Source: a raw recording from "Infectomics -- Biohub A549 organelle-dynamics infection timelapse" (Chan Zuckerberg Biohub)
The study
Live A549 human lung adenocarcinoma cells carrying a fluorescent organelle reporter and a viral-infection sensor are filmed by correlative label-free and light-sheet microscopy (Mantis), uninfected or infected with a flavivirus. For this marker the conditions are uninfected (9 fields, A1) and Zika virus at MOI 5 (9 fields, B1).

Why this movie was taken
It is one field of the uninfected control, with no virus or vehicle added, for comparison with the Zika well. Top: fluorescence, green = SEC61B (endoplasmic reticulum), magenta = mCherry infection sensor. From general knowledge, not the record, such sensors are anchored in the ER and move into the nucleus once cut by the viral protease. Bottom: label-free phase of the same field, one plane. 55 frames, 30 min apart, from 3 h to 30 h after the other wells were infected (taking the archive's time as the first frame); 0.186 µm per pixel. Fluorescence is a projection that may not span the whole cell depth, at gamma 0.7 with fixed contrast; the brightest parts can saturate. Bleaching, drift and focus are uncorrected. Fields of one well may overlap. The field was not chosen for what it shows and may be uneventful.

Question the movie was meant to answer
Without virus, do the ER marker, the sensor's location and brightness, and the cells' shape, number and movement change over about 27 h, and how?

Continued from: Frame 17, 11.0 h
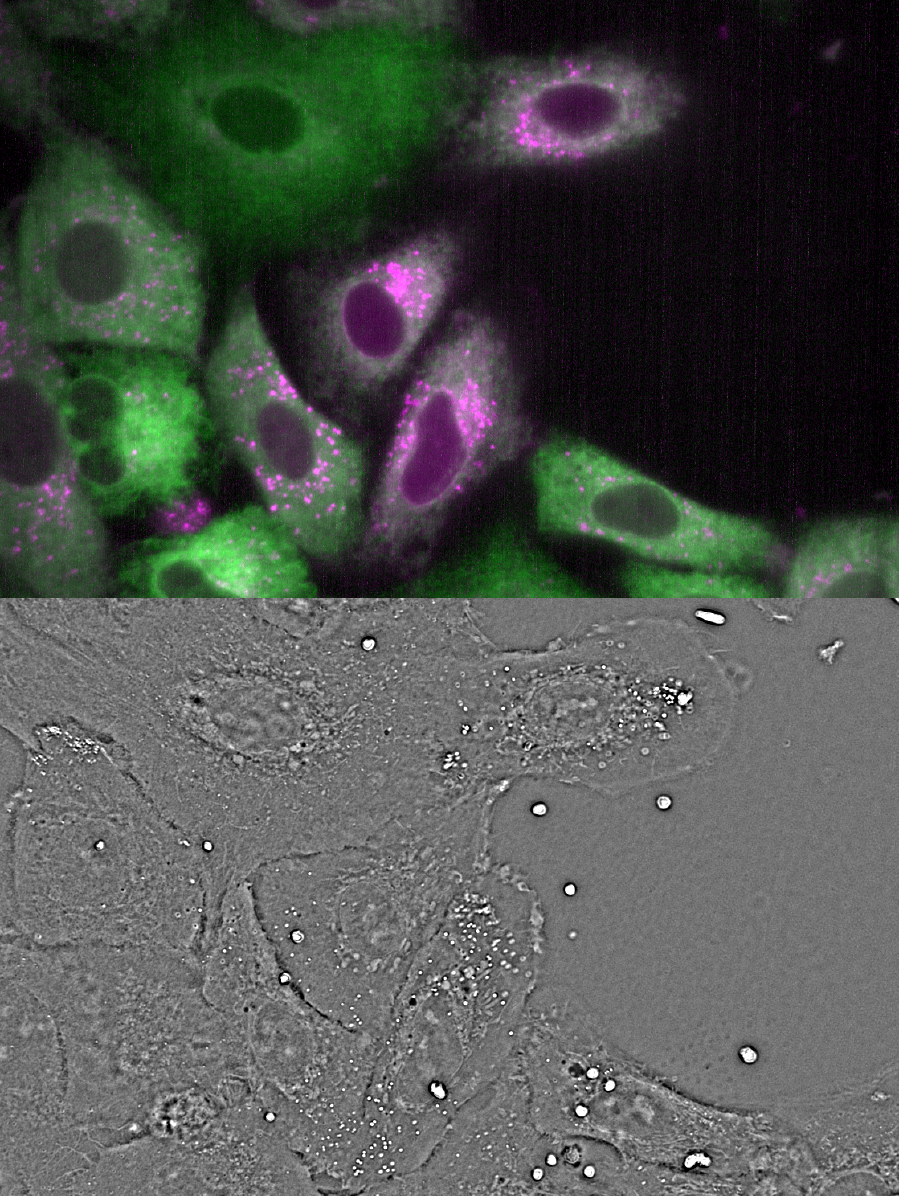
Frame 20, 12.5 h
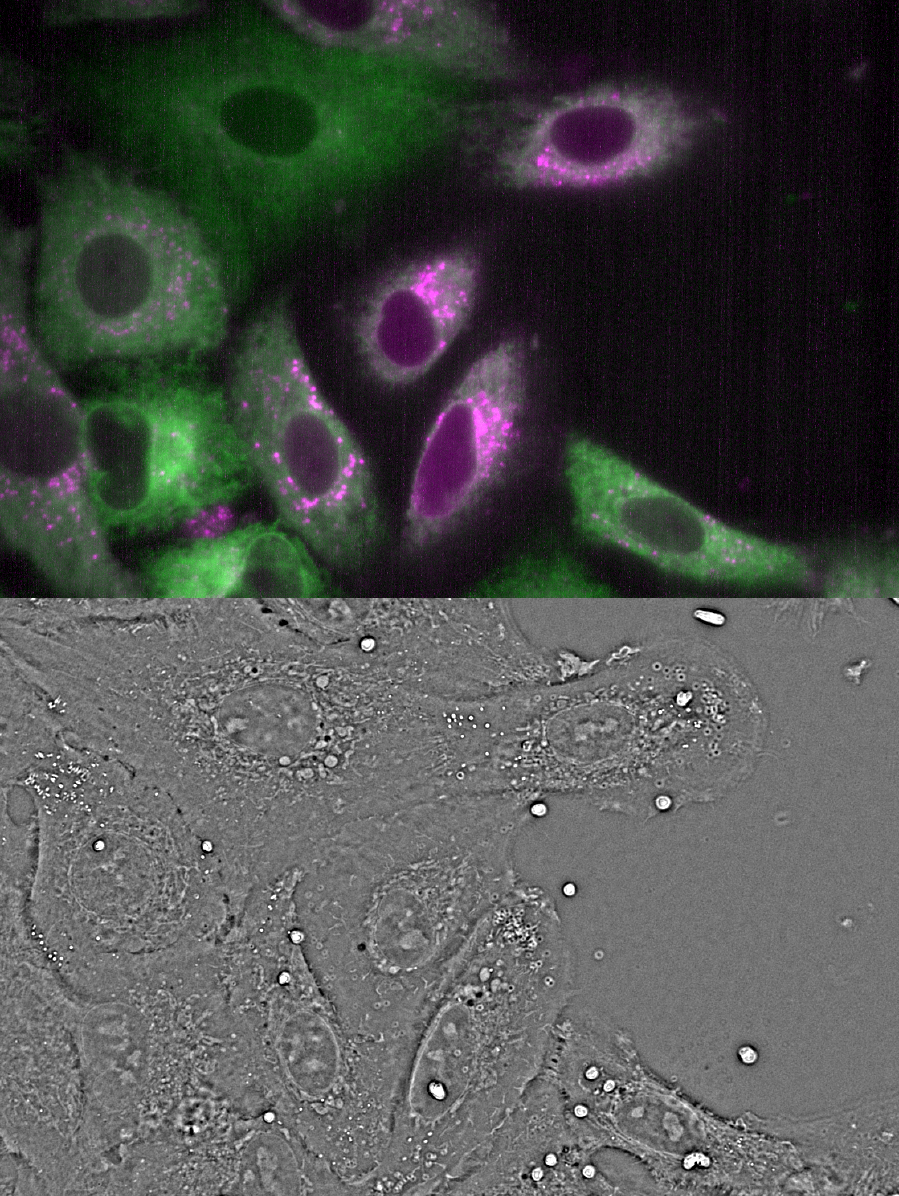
The upper daughter's nucleus is resolving its post-mitotic lobes. At 11.0 h ER separated two rounded compartments; by 12.0 h the separation had thinned, and by 12.5 h they read as one horseshoe-shaped nucleus around an ER-filled notch. They were therefore probably joined lobes, opening out as the nucleus expanded and the daughter spread. The lower daughter's enlarged nucleus now shows a curved, SEC61B-bright line, possibly an envelope fold. Neither nucleus concentrates sensor.

The right-hand central cell has gathered its puncta on the gap-facing side of its nucleus, mostly by 11.5 h, while the nucleus smoothed again; this fits microtubule transport of lysosomes or Golgi-linked membranes. The lower punctate cell's puncta have moved closer around its nucleus.

Much of the sheet's apparent advance is again shared displacement, since debris over bare substrate shifts with it. Nuclear haze persists in the sensor-rich cells, and one entering from the top shows it too, strengthening the case for an uninfected nuclear baseline.

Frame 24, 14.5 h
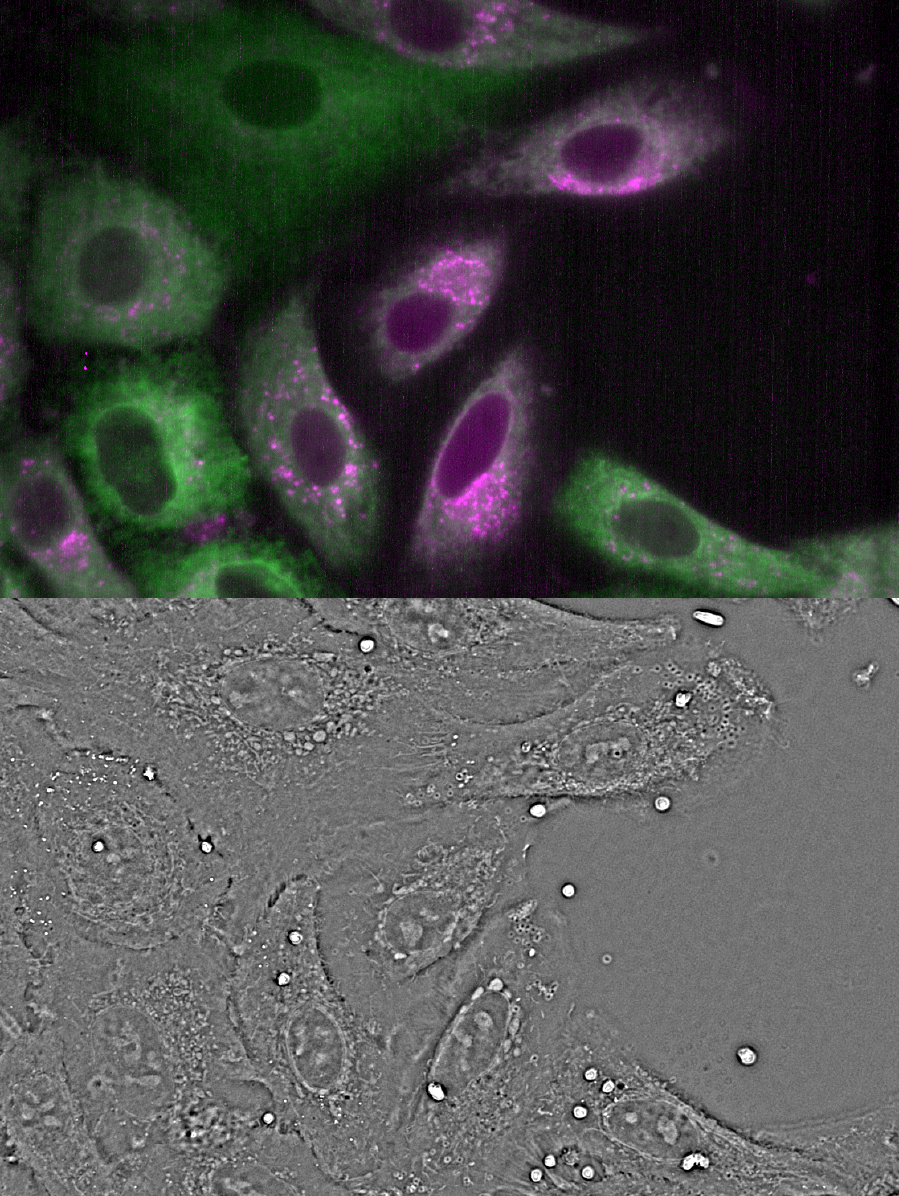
The cell at the left edge has divided. Its large nucleus was intact at 12.5 h, but by 13.0 h the cell had drawn in on retraction fibres and its nucleus had given way to a narrow, oblique ER-poor zone, probably the metaphase plate. A small nucleus had re-formed by 14.0 h and was enlarging beside clustered puncta at 14.5 h; its sister must lie out of view. This nucleus shows no sensor accumulation beyond the usual haze.

The earlier upper daughter's nucleus has rounded out: its ER-filled notch became a shallow dent by 13.0 h and was nearly gone by 13.5 h. As the lobes opened without separating, they belonged to one nucleus, probably smoothed as the envelope expanded.

The right-hand central cell has reversed its internal arrangement. Its puncta stayed gap-facing until 13.5 h, then gathered below the nucleus by 14.5 h as the nucleus moved toward the upper tip. Motor transport and nuclear movement probably both contribute. The left-hand cell's compact cluster has instead opened into a mesh.

The isolated cell kept a smooth lamella to 14.0 h, then ruffled and narrowed at its front while its ER trailed toward the sheet. Above it, the top cell pushed a pointed process toward the gap.

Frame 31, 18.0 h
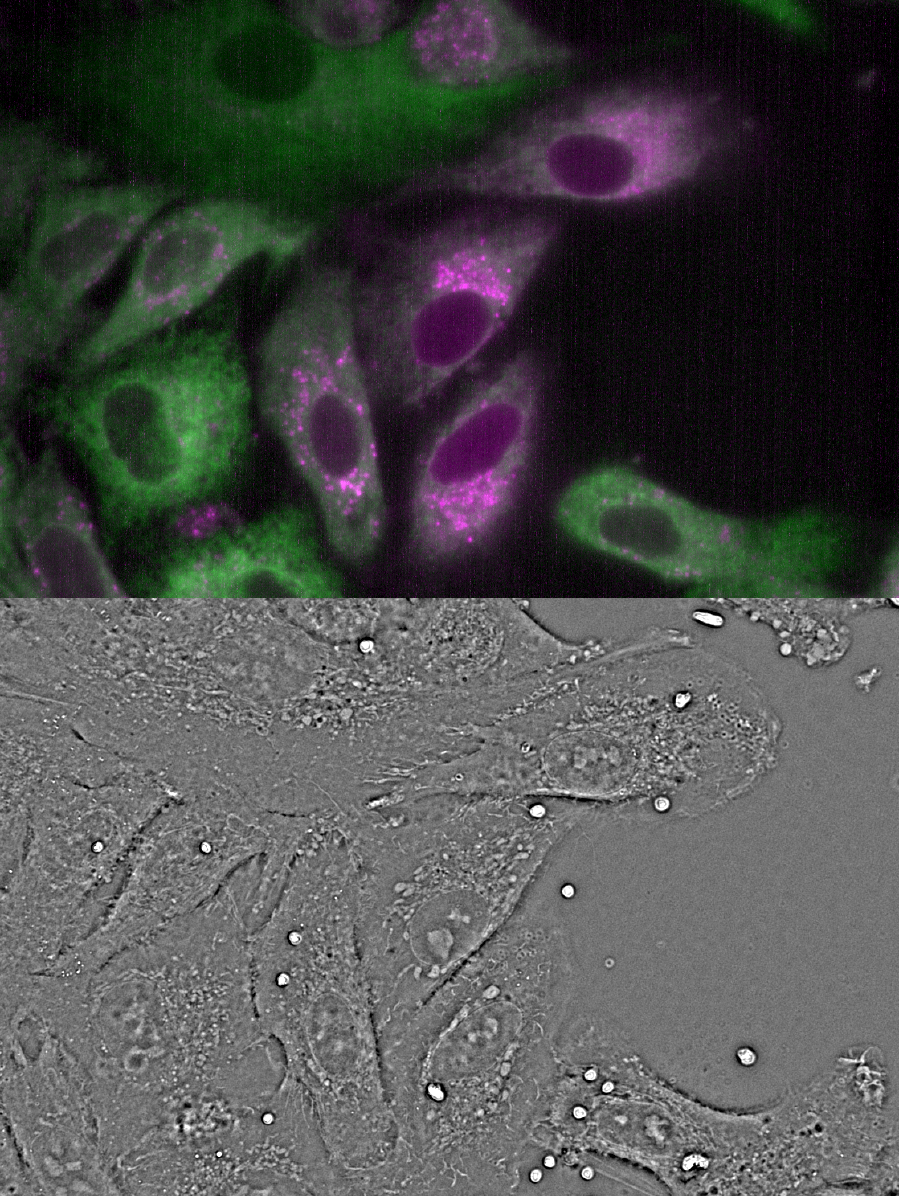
The sheet is still proliferating without virus. The rounded-nucleus cell above the earlier daughters kept its nucleus until 15.5 h, but by 16.0 h it had rounded up on retraction fibres, its ER surrounding a narrow SEC61B-poor bar, probably the metaphase plate. Two daughters had separated by 16.5 h, had nuclei and were respreading by 17.0 h, then elongated by 18.0 h. The top cell divided almost in step. Its sensor puncta ringed the nucleus at 16.0 h, it rounded on retraction fibres with puncta in two groups either side of an ER-poor zone at 16.5 h, and two compact daughters lay apart by 17.0 h, flattening by 18.0 h. Neither division left an obvious sensor-filled nucleus, though puncta overlie one top daughter's.

The isolated cell rebuilt a broad lamella by 15.0 h, and its sensor cluster moved ahead of the nucleus, as organelles often do in polarizing cells. The left-hand central cell spread, its puncta staying on one side of the nucleus.

The earlier upper daughter's nucleus is notched again beside dense ER, so its rounding was temporary. Nuclear haze otherwise persists without a convincing rise.

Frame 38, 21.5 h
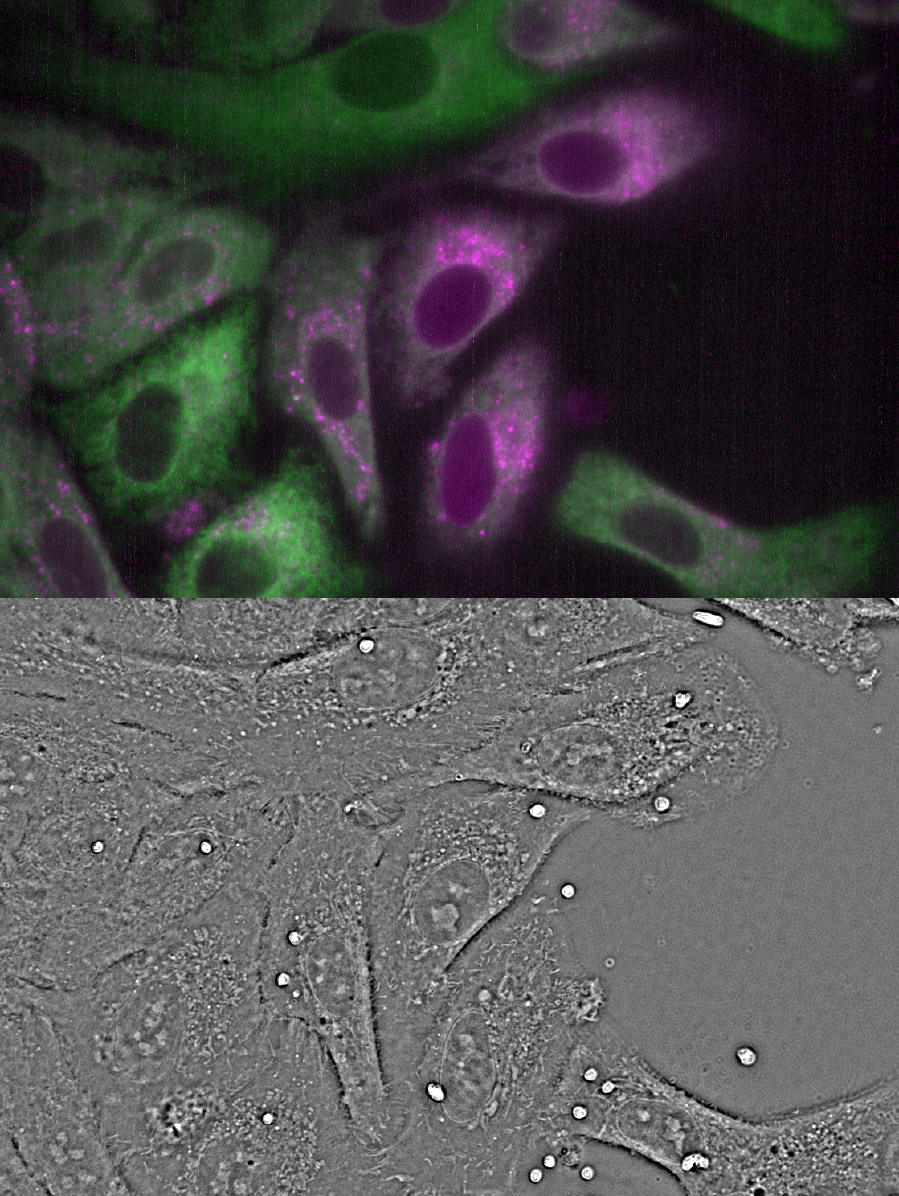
The recent daughter cells are completing their return to the sheet. The elongated left-hand pair spread into broad, flat cells, and the gaps beside them had closed by about 20.0 h in phase. One top daughter flattened too, its nucleus now distinct from the puncta that overlaid it, so that overlap was not sensor entry.

The right-hand central cell turned its nucleus upright after 19.0 h, while its puncta swung the same way from below it to the gap-facing side. This shared rotation suggests cytoskeletal coupling between nucleus and organelles, perhaps by dynein, as in other cells. The large top cell's nucleus travelled about 18 µm toward the gap, faster after 20.0 h, while the isolated cell's nucleus barely moved.

The earlier upper daughter's nucleus was crossed by an ER-rich line at 19.0 h but smooth by 20.5 h, so its creases continue to form and resolve. Nuclear sensor haze persists without a convincing rise. The faint sensor patch beyond the right-hand central cell appears only at 21.5 h, where phase shows a feathery clump against the cell edge; it may be passing debris or a ruffle.

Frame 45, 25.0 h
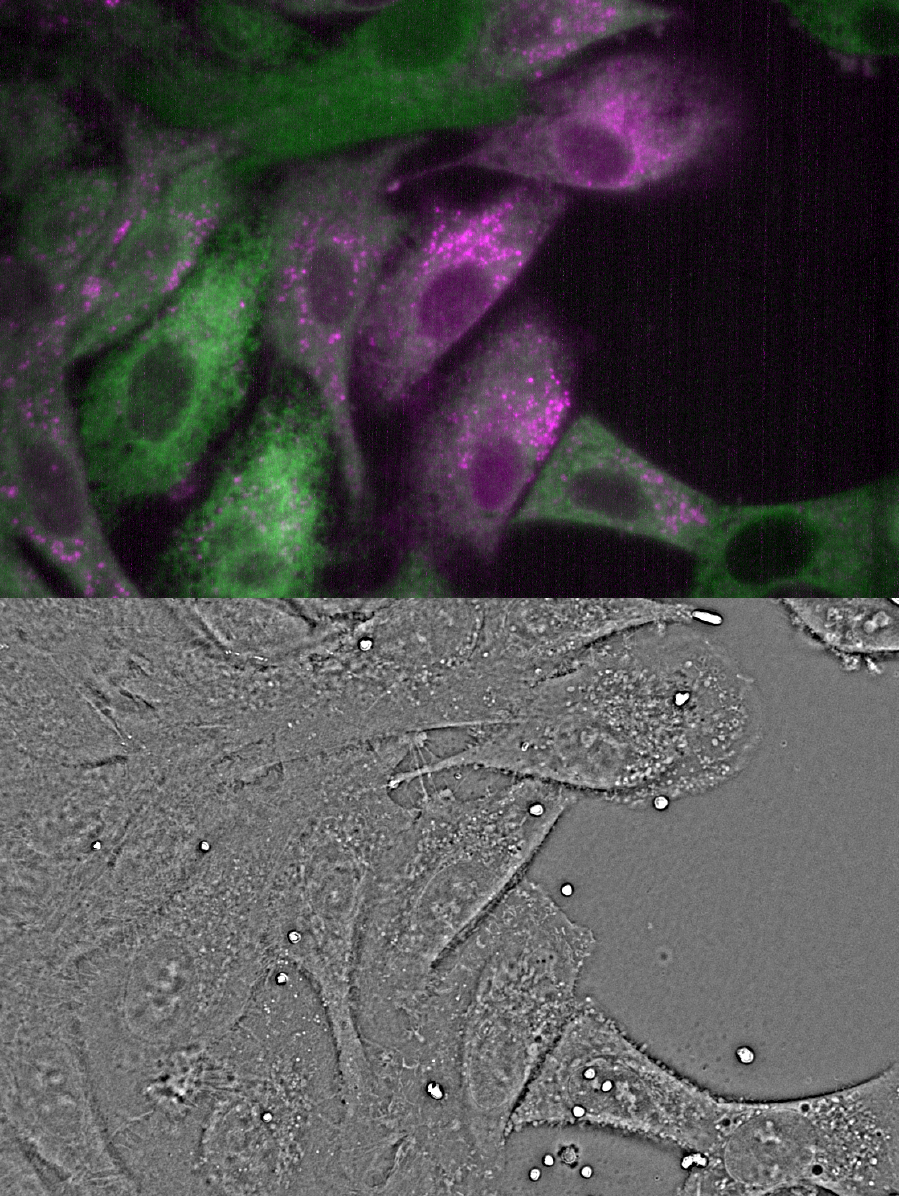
The isolated cell is gathering in its rear while keeping a broad lamella toward the gap. By 23.0 h its trailing edge had narrowed to a tail crossed by fine strands in phase, with sensor at the tip by 24.0 h. Its nucleus barely moved, so this looks like actomyosin-driven retraction against lingering adhesions rather than whole-cell advance.

The lower-right cell's nucleus moved about 10 µm toward the right-hand central cell, and the two formed a straight, tight border by 25.0 h, leaving a larger bare area behind. The central cell's puncta gathered near that border by 24.5 h, perhaps by microtubule transport toward the new contact. A SEC61B cell at the top edge also divided: it was rounded on radiating retraction fibres at 22.5 h, and two daughters lay side by side by 23.0 h.

After 23.5 h, ER overlay several nuclei and blurred their edges, most likely because the optical plane dropped basally as phase nuclei also faded. Sensor signal over those nuclei rose slightly along with the ER, so this isn't sensor export or nuclear shrinkage; without virus, I still see no convincing nuclear accumulation.

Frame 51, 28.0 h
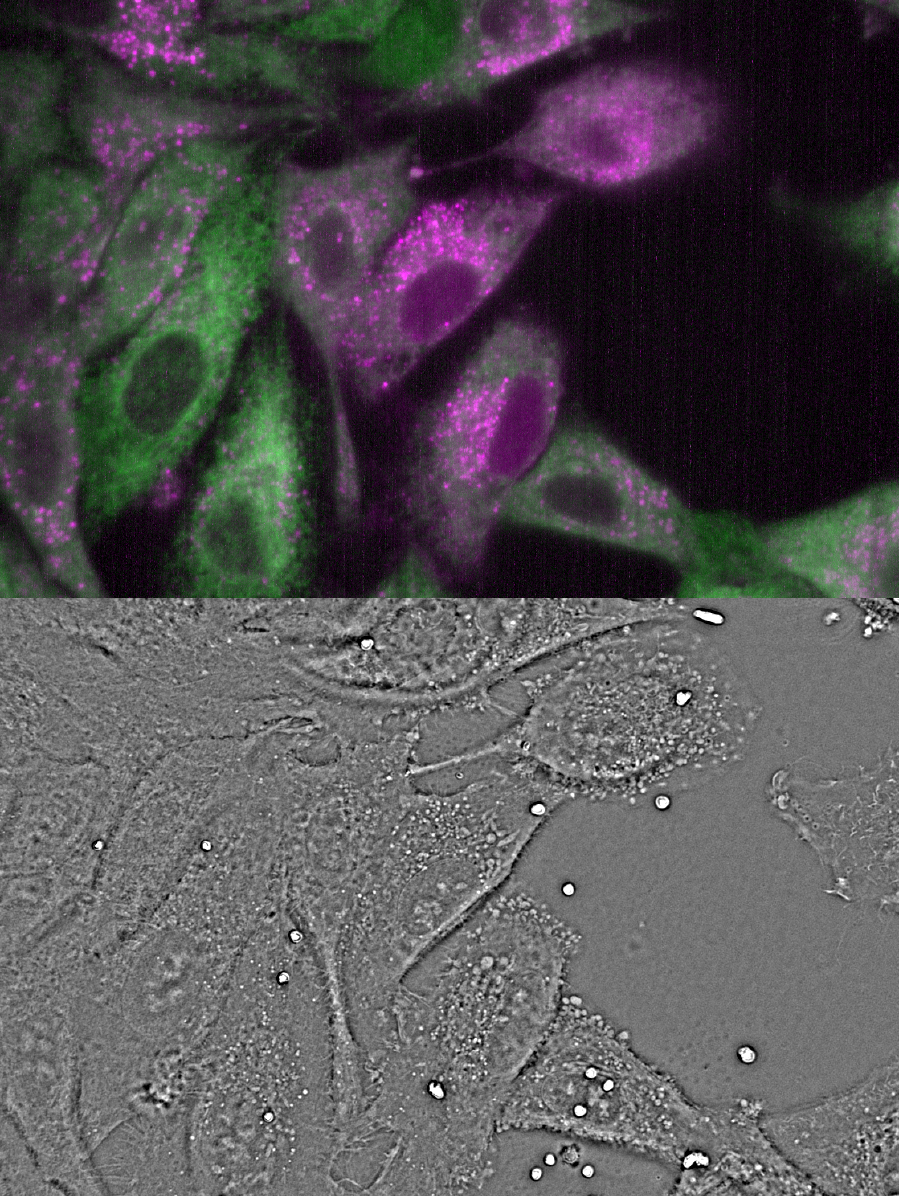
The right-hand central cell has swapped its internal layout: its nucleus lengthened and shifted against the gap-facing border by 26.5 h, while its puncta left that side and spread over the sheet-facing side by 27.5 h. So the gathering at the new contact was transient, which weakens my idea of transport targeted to it. Nuclear movement probably displaced organelles there, with motors redistributing them.

The large SEC61B-rich top cell kept its long extension under slow thinning until 27.5 h, then lost most of it within half an hour. Phase shows a thick curved margin and newly bare substrate around the isolated cell's thin tail, suggesting abrupt adhesion release under actomyosin tension. Rounding for mitosis is possible.

Another cell advances a ruffled lamella from the far side of the gap, mostly after 27.0 h.

Nuclei are crisper again, including the lower daughter's, so the earlier ER overlay was probably optical. The isolated cell's sensor has brightened across its cytoplasm by roughly a quarter since 25.0 h while its body thickened, through greater depth in the projection or real accumulation. Haze persists in sensor-rich cells, without convincing nuclear accumulation.

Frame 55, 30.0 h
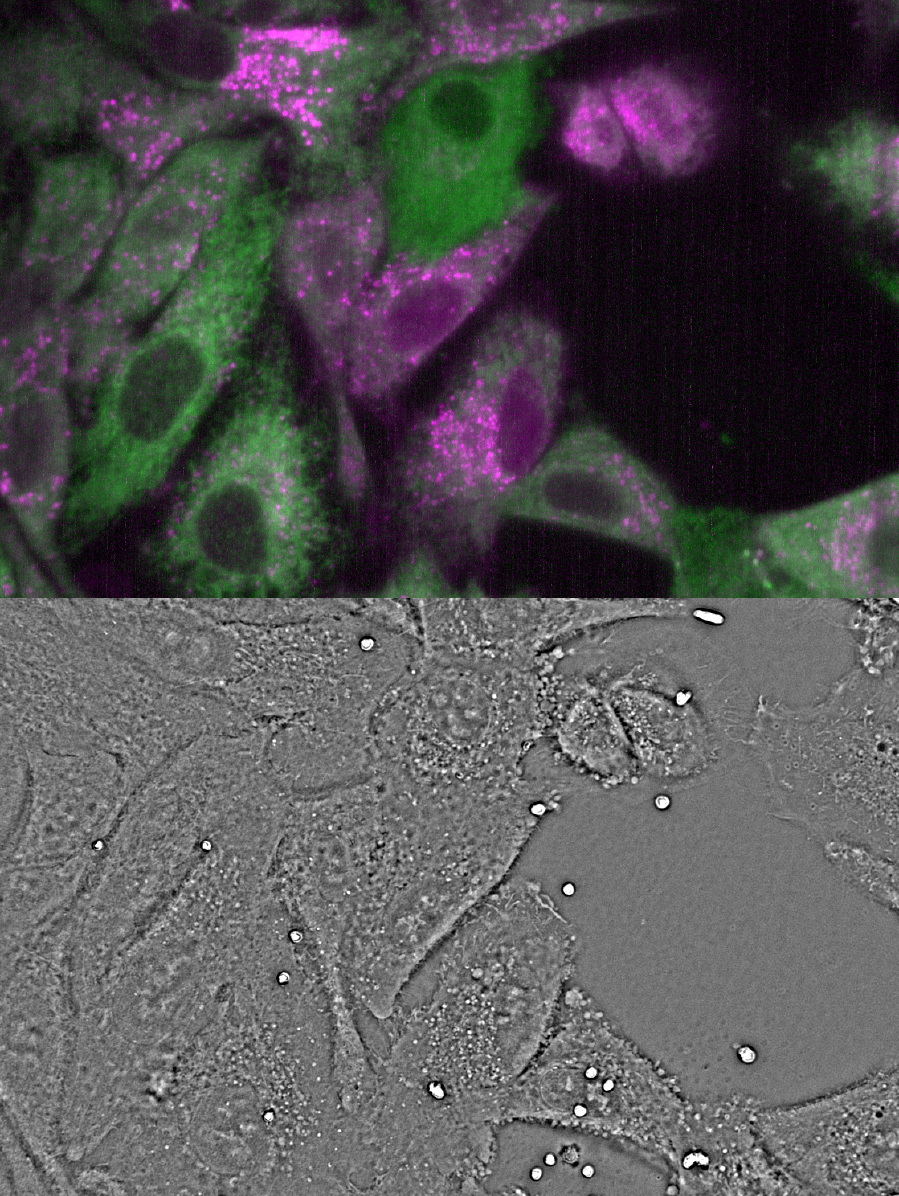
The isolated cell has divided. It was still spread on its tail at 28.5 h, but by 29.0 h it had released the tail and rounded up, then shown short retraction fibres by 29.5 h. Sensor then ringed a darker centre, probably where chromosomes and spindle excluded ER. At 30.0 h two compact daughters press together along a sharp border. They carry the sensor mainly in the cytoplasm, although their nuclei aren't resolved well enough to judge haze.

A SEC61B-rich cell with few sensor puncta, probably the top cell that lost its extension, was compact with a lobed, blebbing margin at 28.5 h, then pushed into the vacated space by 29.0 h. It led with broad, ER-filled cytoplasm, small blebs beading its front, and its nucleus followed by 29.5 h. I saw no ER-poor plate or paired daughters, which weakens my suggestion of mitosis there. As its front met the left-hand central cell, that cell's dense upper puncta thinned, perhaps displaced or overlain.

Without virus, the film ends with cells still dividing and migrating, and nuclear haze persisting in sensor-rich cells without convincing accumulation.

